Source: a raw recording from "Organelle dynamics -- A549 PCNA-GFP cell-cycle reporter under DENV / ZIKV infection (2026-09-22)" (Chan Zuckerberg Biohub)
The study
Live A549 human lung adenocarcinoma cells, endogenously tagged with PCNA-GFP, were left uninfected or infected with Dengue or Zika virus at MOI 5 (70,000 cells seeded per well) and imaged in 3D on the mantis correlative label-free and light-sheet microscope.

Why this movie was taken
It is one of 28 fields of the uninfected control, well C2, filmed for comparison with Dengue (C3) and Zika (C4) wells. Fields of one well can overlap, so they are not independent replicates. Left panel: PCNA fluorescence (white), a reporter of S-phase DNA replication foci. Right panel: label-free phase of the same field, one plane. No channel reports infection, and virtual stains of nucleus and membrane are not shown. 91 frames, 30 min apart, from 3 h to 48 h after the other wells were infected; 0.227 µm per pixel. Fluorescence is a projection that may not span the whole cell depth, reduced in size, gamma 0.55, fixed contrast; the brightest parts can saturate. Bleaching, drift and focus are uncorrected. The field was not chosen for its content and may be uneventful.

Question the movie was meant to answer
How do PCNA signal, nuclei and cell appearance behave over about 45 h without virus?

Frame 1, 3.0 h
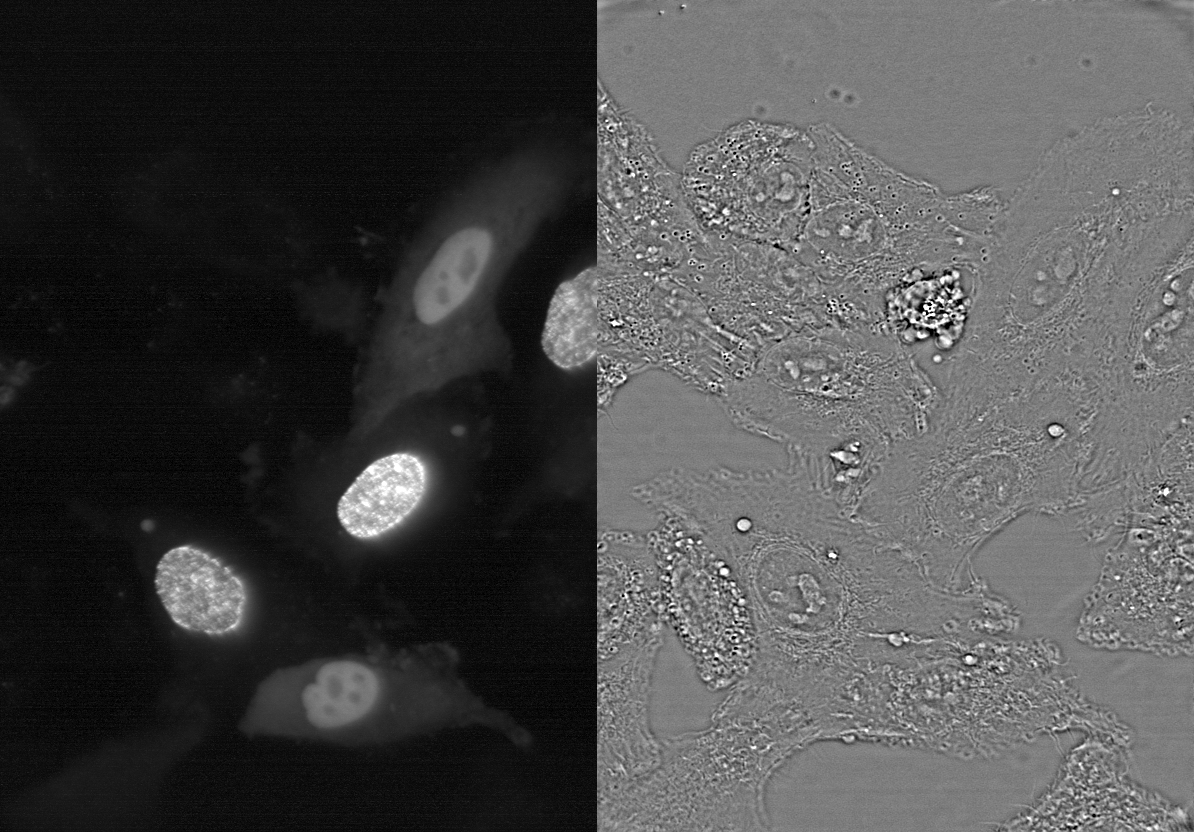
These A549 cells are adherent lung adenocarcinoma cells that should be cycling freely, with no virus present. PCNA is the trimeric ring that clamps DNA polymerases to the template. In G1 and G2 it is mostly diffuse in the nucleus and excluded from nucleoli, while in S phase it loads at clusters of active forks and forms foci whose pattern shifts as early-, mid- and late-replicating chromatin is copied. Followed over 45 h, it should time S phase and division, giving the baseline against which Dengue and Zika wells are judged.

The cells are already out of step with one another. Three nuclei are replicating DNA: their PCNA is packed into many foci, and the lower-left one has foci lining its rim, which suggests mid-S. Two other cells hold diffuse nuclear PCNA with dark nucleolar gaps and a clear cytoplasmic pool, so they are outside S phase, though one frame cannot separate G1 from G2.

Many spread cells with visible nucleoli in phase show little or no PCNA, probably because they carry no tag or express it weakly, so the reporter follows only a subset. The monolayer is open, leaving room to migrate and divide. One compact, highly refractile cell is covered in blebs; it could be dying, or alive and poorly spread, and one frame cannot tell.

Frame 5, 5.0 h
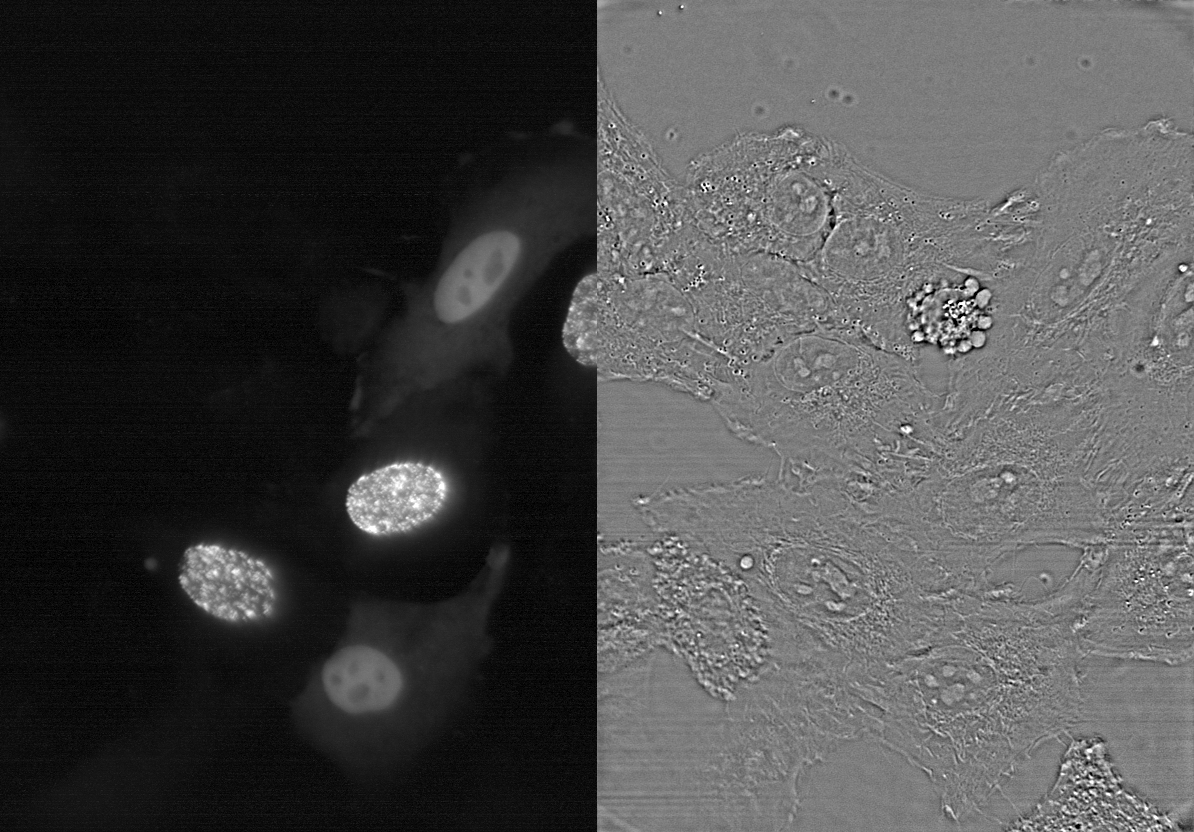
The replicating cells are moving through S phase. As clusters of early-firing forks finish, PCNA unloads and reloads where later chromatin is being copied, so the foci reorganise without the nucleus leaving S phase. In the lower-left nucleus, fine, crowded foci with a marked rim at 3 h become coarser, better-separated clumps by 5 h, consistent with a shift from mid toward later S. The central nucleus changes the same way but remains more densely packed, so it probably lags. Both non-S cells keep diffuse PCNA with clear nucleolar gaps, and neither begins replicating.

The lower non-S cell is actively remodelling: it withdraws its long process, sends protrusions in new directions, and its indented nucleus becomes rounder by about 4 h, probably as cytoskeletal load on it changes. Spreading neighbours narrow the gap between them. The blebbed cell stays compact, but its blebs are replaced by new ones in every half-hour frame. That renewal needs a working actin cortex, so it is not an inert corpse, although it could still be dying, and it shows no sign of mitosis. No division is visible.

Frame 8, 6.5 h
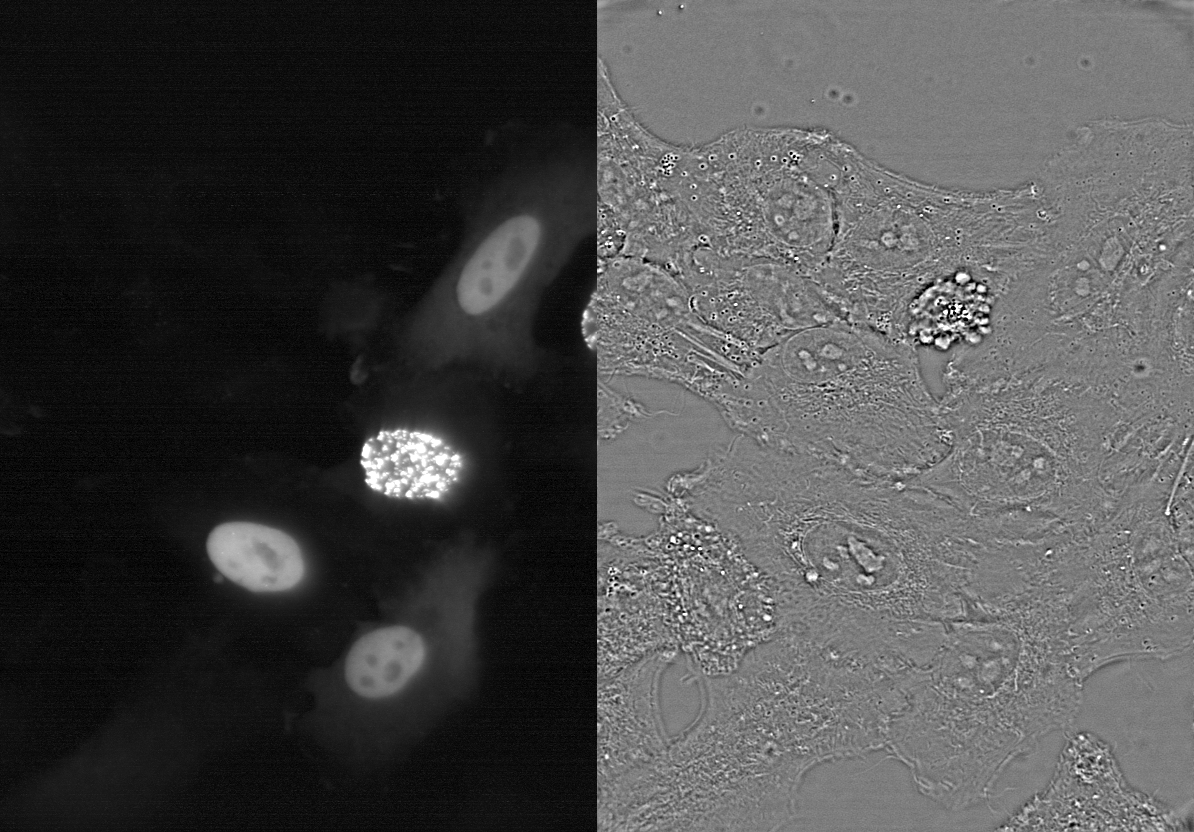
The lower-left cell finishes replicating its DNA and enters G2, giving the movie its first clear S-phase exit. At 5.5 h its PCNA is still loaded in coarse, bright late-S foci. By 6.0 h only small foci remain, many along the nuclear rim, over a diffuse pool, and by 6.5 h the nucleus is essentially smooth with dark nucleolar gaps. As the last forks finish, PCNA is unloaded from DNA, a step that in other work depends largely on the ATAD5 complex (PMC6546911), so signal moves from foci to nucleoplasm without needing degradation.

The central cell follows: its foci coarsen and brighten, and at 6.5 h it is still fully loaded in clumps like those its neighbour had at 5.5 h, so it lags by at least an hour. The replicating nucleus at the field edge coarsens too.

The new G2 nucleus holds more diffuse PCNA, with less visible cytoplasmic pool, than the two non-S cells. They may therefore be in G1, although expression could differ between cells.

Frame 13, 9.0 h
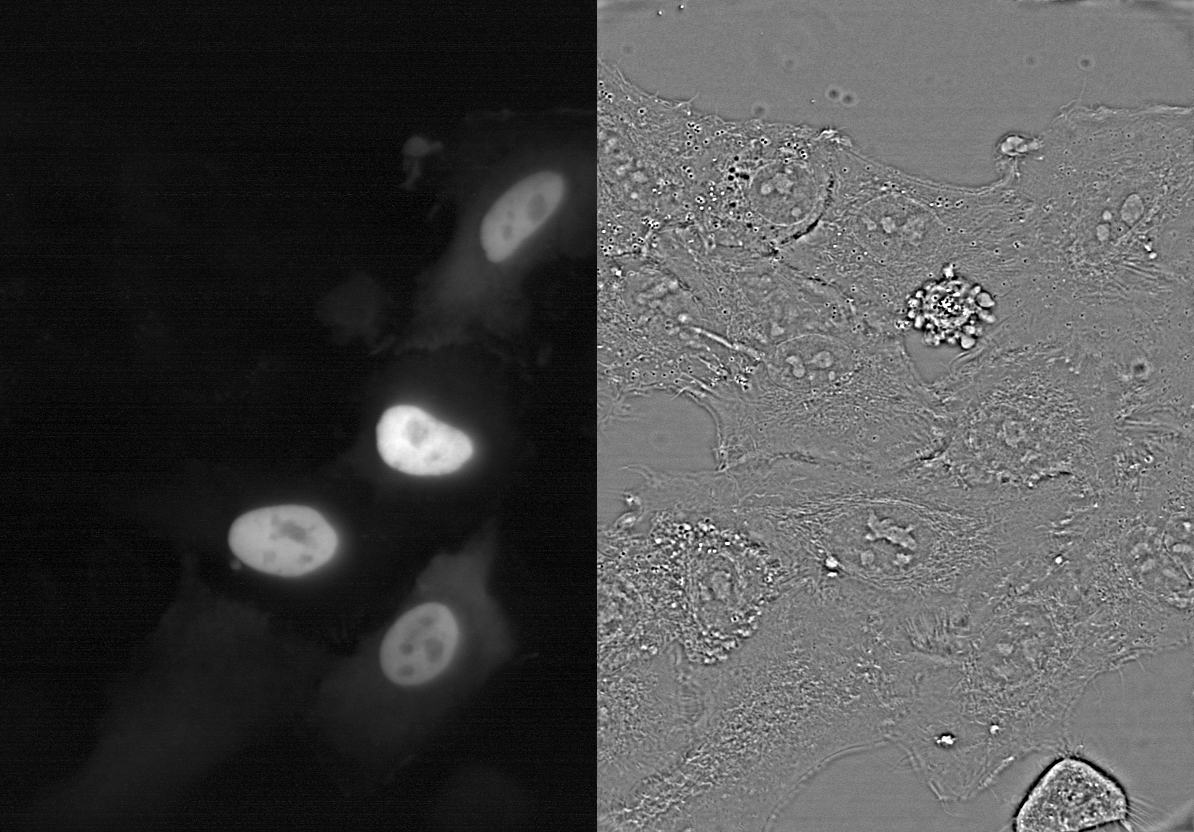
The central cell now leaves S phase as well. Its PCNA is still loaded in coarse late-S foci at 7.0 h, falls to scattered foci over a rising diffuse pool at 7.5 h, and is almost smooth by 8.0 h. It repeats its neighbour's sequence about 1.5 h later. In both cells the last clusters clear within about an hour, probably because the remaining late-replicating domains finish together and little new chromatin is left for PCNA to reload on. The first G2 nucleus enlarges modestly, consistent with G2 growth, though flattening could contribute. The central nucleus is brighter, so G2 level differs between cells.

The two non-S cells stay free of foci, and the replicating cell at the edge leaves view before finishing.

Between 8.5 and 9.0 h, a weakly labelled cell at the lower border abruptly rounds into a refractile, smooth-edged body with thin fibres still attached. It is probably entering mitosis, although retraction before death remains possible until chromosomes or daughters appear.

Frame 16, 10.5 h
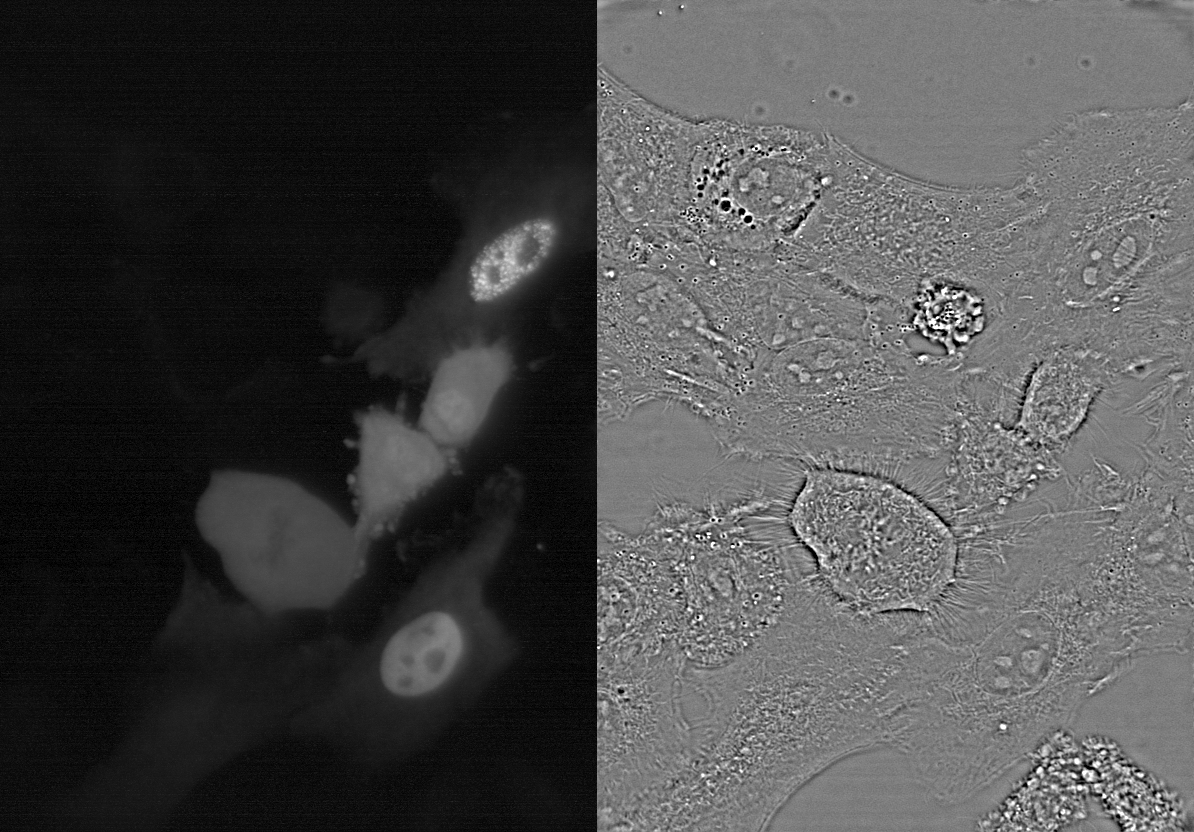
The two G2 cells enter mitosis, and the central one overtakes its neighbour despite finishing S phase later: its G2 lasts about 2 h, against nearly 4 h. Its chromatin looks slightly granular at 9.5 h, perhaps early condensation. By 10.0 h it has rounded and nuclear-envelope breakdown has released PCNA throughout the cell, so the dimming is largely dilution. By 10.5 h it has split into two spreading, blebbed daughters. One already concentrates PCNA in a small nucleus, suggesting its envelope is re-forming and import has resumed. The lower-left cell has now lost its nuclear boundary too. A dark central band, probably chromosomes congressing to the plate, excludes PCNA, while retraction fibres hold the rounding cell to the substrate.

The upper non-S cell starts replicating: fine foci appear by 10.0 h and sharpen by 10.5 h, supporting G1 for that cell. The lower one stays focus-free.

The rounded cell at the lower border was mitotic: it becomes two joined, blebbing daughters by 9.5 h, which then spread.

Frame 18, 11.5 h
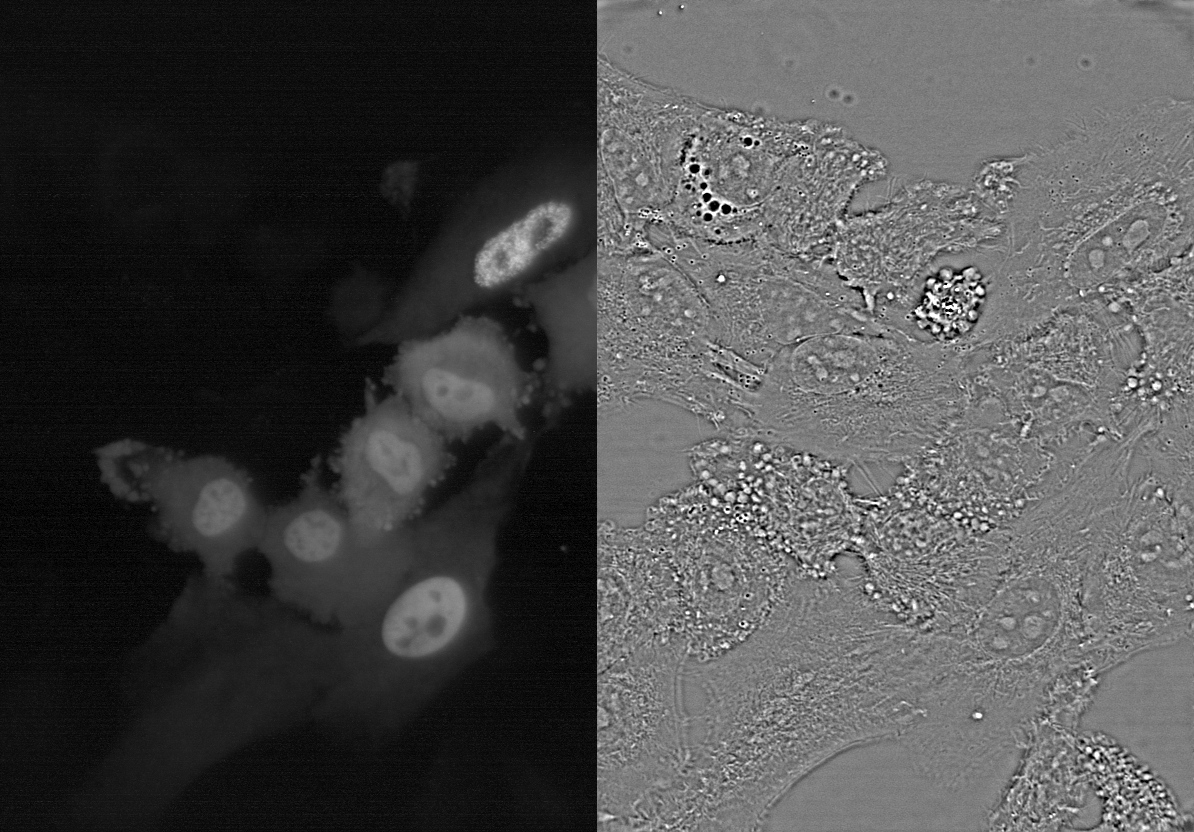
The lower-left cell completes mitosis, confirming that its dark central band at 10.5 h was the metaphase plate. By 11.0 h it has cleaved into two joined, blebbing daughters with PCNA still spread through the cell; by 11.5 h each has a small nucleus enriched in PCNA, so the envelope has re-formed and import has resumed. Envelope loss to cleavage therefore took less than about 1 h. These new nuclei have several small dark gaps, whereas the older central daughters have larger nuclei with fewer, bigger gaps, probably as reassembling nucleoli fuse early in G1. Both pairs keep a large cytoplasmic PCNA pool, supporting the view that this marks G1.

A weakly labelled cell beside the droplet-rich one rounds into a sphere on retraction fibres at 11.0 h and is replaced by two spreading cells by 11.5 h, almost certainly a rapid division.

The upper cell continues S phase with dense foci in an elongating nucleus; the lower non-S cell stays focus-free. A cell with diffuse PCNA and a blebbed margin enters at the edge, perhaps also dividing.

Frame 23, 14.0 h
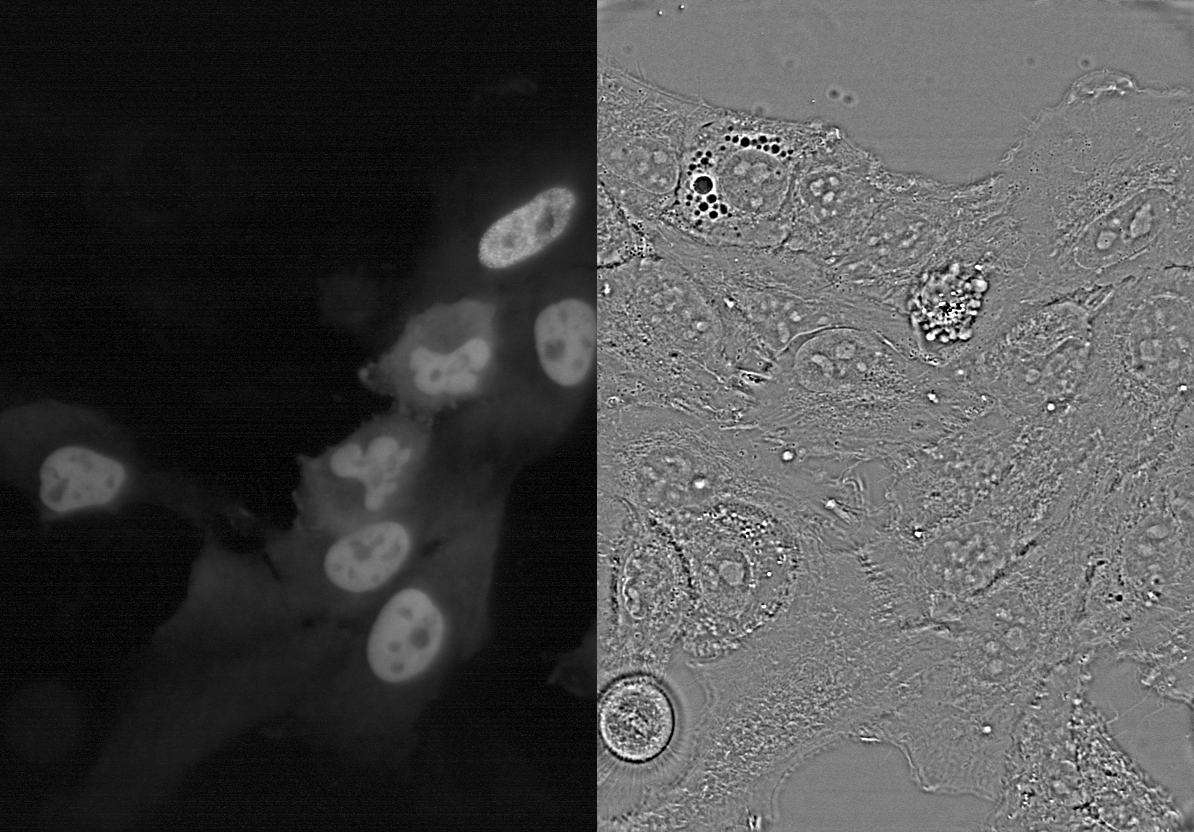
The newborn cells settle into G1, but the two pairs do so differently. The lower-left daughters flatten, lose their blebs and enlarge smooth oval nuclei as PCNA import continues; one crawls away from its sister behind a long leading process. The central daughters stay compact with a large cytoplasmic PCNA pool, and their nuclei fold progressively, reaching several lobes by 14.0 h. Because these nuclei were much smoother at 11.5 h, the folding probably reflects cytoskeletal forces on a soft nucleus in a poorly spread cell, though a segregation error cannot be excluded. No daughter shows replication foci.

The upper cell is still in S phase about 4 h after onset. Its foci become finer and less contrasted, without late-type clumps, though focus may contribute. The lower non-S cell remains focus-free.

The edge cell loses its blebs and shows an enlarging diffuse nucleus, consistent with a recent division. At 14.0 h a weakly labelled cell at the lower-left border has rounded into a smooth sphere, probably entering mitosis.

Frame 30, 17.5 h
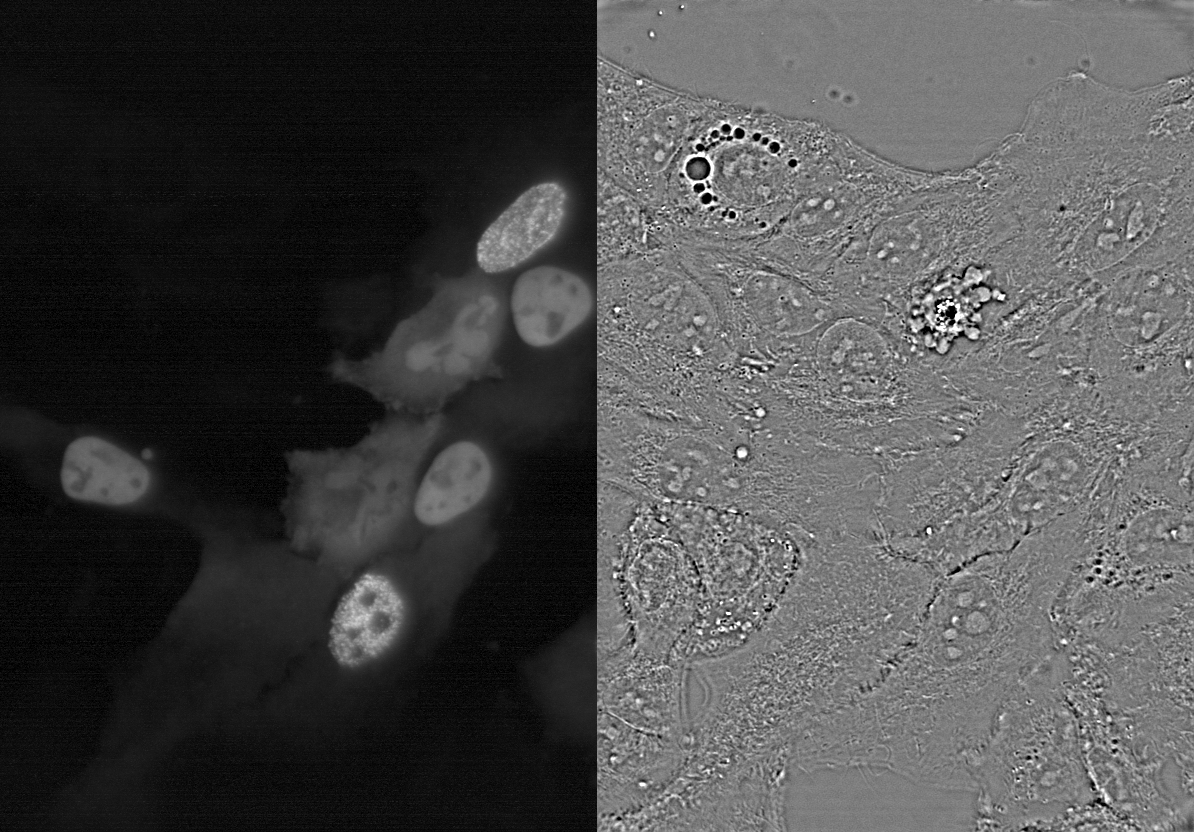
The lowest labelled nucleus switches into S phase. It is smooth at 16.0 h, but by 16.5 h PCNA is loaded at many crowded foci that spare the nucleoli, and these stay bright through 17.5 h. If this is the lower non-S cell followed from the start, it was focus-free for at least 13 h. The upper cell is still replicating about 7.5 h after onset, now with sharper foci and some rim labelling, suggesting mid-S.

The central daughters lose their nuclear PCNA enrichment: one between 14.0 and 16.0 h, its sister around 17.0-17.5 h. Both stay spread, which argues against mitosis. PCNA probably leaks through ruptured envelopes of these folded nuclei, although failed import, flattening or reduced PCNA could contribute. Both being affected hints at a defect inherited from their mother's division. Their cytoplasmic pool is therefore no longer safe evidence for G1.

The rounded cell at the border gives way to blebbed cells by 14.5 h, which then flatten, so it probably divided.

